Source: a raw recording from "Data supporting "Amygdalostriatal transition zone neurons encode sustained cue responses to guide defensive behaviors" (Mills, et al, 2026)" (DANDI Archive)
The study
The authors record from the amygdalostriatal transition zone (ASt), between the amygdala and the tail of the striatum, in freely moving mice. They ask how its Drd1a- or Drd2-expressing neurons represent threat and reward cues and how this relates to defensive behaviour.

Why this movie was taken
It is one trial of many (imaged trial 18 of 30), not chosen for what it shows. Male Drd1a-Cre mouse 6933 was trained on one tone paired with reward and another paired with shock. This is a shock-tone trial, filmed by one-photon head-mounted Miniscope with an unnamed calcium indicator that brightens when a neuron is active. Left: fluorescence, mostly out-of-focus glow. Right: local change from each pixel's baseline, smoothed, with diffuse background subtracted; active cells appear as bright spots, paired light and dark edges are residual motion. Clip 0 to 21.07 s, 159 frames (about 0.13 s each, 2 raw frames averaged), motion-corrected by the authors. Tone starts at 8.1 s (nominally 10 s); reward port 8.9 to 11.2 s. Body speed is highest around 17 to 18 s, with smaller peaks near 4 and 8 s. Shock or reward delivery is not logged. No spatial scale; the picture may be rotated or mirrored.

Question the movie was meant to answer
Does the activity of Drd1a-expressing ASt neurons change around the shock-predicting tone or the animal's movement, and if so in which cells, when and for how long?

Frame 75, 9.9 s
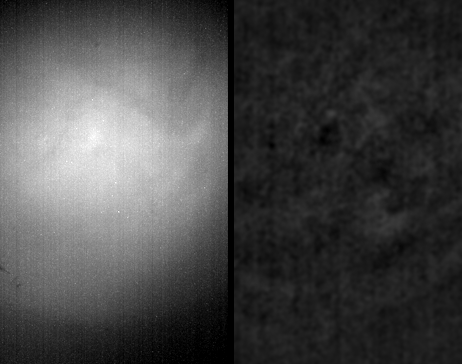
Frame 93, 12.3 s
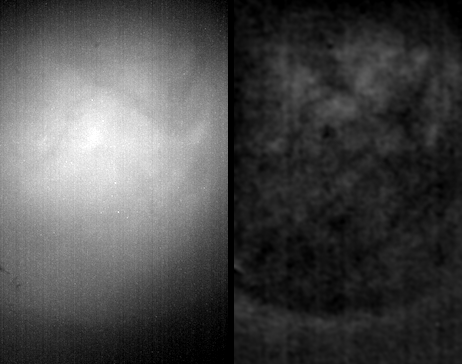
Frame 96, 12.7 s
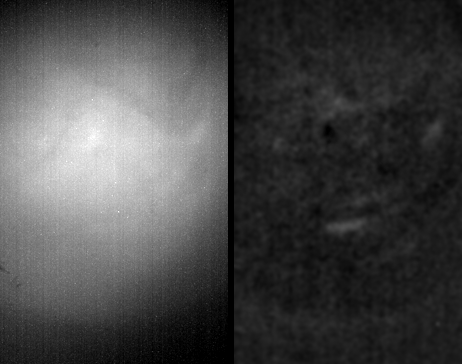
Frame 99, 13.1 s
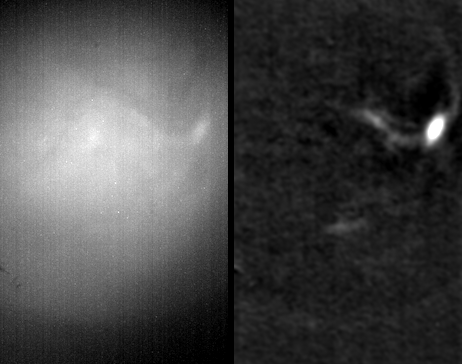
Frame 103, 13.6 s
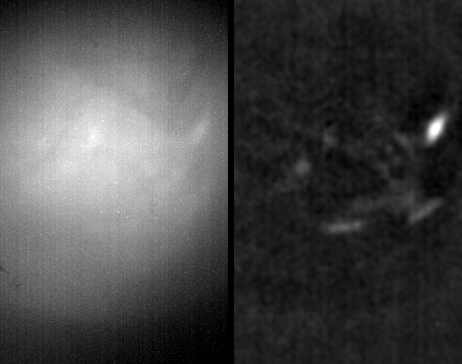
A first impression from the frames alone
A second, weaker below-baseline dip appears at the mid-field neuron during the tone. Seen: besides the described hollow at the central neuron, a fainter dark spot lies at or very near the mid-field cell at about 9.9, 10.8 and 12.0 s, and again, compactly, at 15.6 s, several cell widths from the flare then present. Both cells were active before the tone, and both are raised after 18.5 s. This cell is not clearly active again until 18.7 s. Inference: neurons with ongoing activity may be held down during the threat tone and then released, so the tone response could be suppression rather than excitation. Alternatives are a baseline raised by each cell's own active periods, background subtraction, or slow focus change.

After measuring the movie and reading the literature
Two neurons dim after earlier activity, not tone-locked
In one threat-tone trial, two neurons really do become dimmer than they were at the start of the clip, but one was already fading before the tone and both brighten again before its nominal end, so the trial does not show that the tone held the cells down.

What cannot be tested comes first: deciding whether the tone suppresses these cells needs their other trials, and none was available. This is 2 of 2 named cells in 1 trial of 1 mouse.

The second dark spot is real. In the fluorescence panel, with only 0-3 s as reference, the mid-field neuron falls 0.49 raw units below its surround at 9.5-12.2 s, as does the central neuron; none of 400 non-cell sites fell so far. At 15.3-15.9 s the mid cell is again low, 0 of 400 sites matching it. The dip appears against every ring sector. Field dimming and lateral shift, checked with injected shifts, are too small to cause it.

The proposed meaning, cells held down by the tone and then released, is not supported. The mid cell begins falling at about 6.6 s, before the tone at 8.1 s, and no bend at tone onset is favoured. It recovers from about 16.8 s, with the fast running. The central cell is strongly active from 13 s, well inside the nominal tone.

The dark look is strongly shaped by the display. The panel subtracts each pixel's 30th percentile within a 21 s excerpt. Adding purely positive activity with these cells' time courses at empty sites and repeating that processing gave dips of -0.31 and -0.69, against -0.36 and -0.83 for the real cells in the same pipeline. No suppression is needed for a dark spot, if the plateau is silence and the early level was activity.

Several measurements go against my reading. The central cell was steady at 0-3 s, without a clear footprint, and later fell below that level with a bend near 9.3 s (dBIC -6.5), when the mouse was in the port. The mid cell's early decay taken alone ends near zero, so its later fall could be separate, and its tail is slower than most decays in the field. Real reduction, by tone, port or stillness, therefore remains possible.

Single-trial dips are not specific to learning: cells dimming in early tone number 11 of 39 in the three other paired mice and 16 of 28 in two unpaired controls. One trial per mouse and differing fields make this descriptive.

The source paper, the nearest I opened, already reports Drd1a-enriched clusters inhibited by the shock tone, and no difference of the Drd1a average from controls. Only the dependence on prior activity would be new, and it is untested. Seen: two neurons dim and recover. Cause and mechanism: inferred.

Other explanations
1. Suppression by the shock tone (about 17%). For: the paper has Drd1a-rich clusters inhibited by CS-shock; both minima lie in the tone; the central fall below a steady early level. Against: 0 of 2 cells change at tone onset with model support; the central cell is strongly active from 13 s, with about five seconds of nominal tone left; the mid cell recovers from about 16.8 s; dips are at least as common in unpaired controls (16/28 versus 11/39).
2. Quiet linked to port occupancy or low movement (about 18%). For: the mouse is in the port 8.9-11.2 s; central bend at about 9.3 s; mid recovery coincides with the fastest running. Against: the dips outlast port exit; one trial.
3. Optical or processing artefact as the whole cause of the left-panel dip (about 5%). For: a bright blob below the mid cell and an arc near the central one; sharpness falls 1.04 to 1.00; axial focus was not tested directly. Against: all ring sectors, cell-shaped, shift too small, no similar dip at 3 of the 4 other hand-picked cells. The panel's darkness, unlike the left-panel fall, is strongly shaped by its baseline.

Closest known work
Nearest: PMC13592531 (opened, passages), the source paper; same dataset, Drd1a-enriched clusters inhibited by CS-shock in trial averages. Differs: population clusters, not one trial or cells chosen as previously active. Left as new: only the untested idea that inhibition depends on ongoing activity. PMC9897731 (opened, passages): tail-striatum D1R neurons in auditory fear learning respond to footshock, movement onset and, increasingly, the tone; the passages read do not describe below-baseline tone dips. PMC10636191 (abstract only): auditory striatum tone responses potentiate. PMC10435545 (abstract only): dorsal direct-pathway neurons encode behaviour by activation, indirect ones by silencing. PMC8815790 (abstract only): background contamination of calcium traces.

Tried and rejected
Uniform dimming of brighter structures: about 9-fold too small for mid, 3-fold for central. Ring contamination by the neighbouring blob: dip in every sector. Lateral shift: estimator validated, effect too small. Chance at non-cell sites: 0 of 400. Black clipping: at most 0.34% of pixels. Two-frame averaging and three-frame smoothing cannot make a multi-second dip (inference). Excerpting could: a 21 s clip sets a baseline from whatever activity it contains, and the projected, single-plane glow mixes depths. My re-made panel gave dips about twice the supplied panel's size (-0.36, -0.83 versus -0.17, -0.41), so compare only within it. Fits after 19.3 s were too short to use. Averages over this mouse's other trials could not be made.

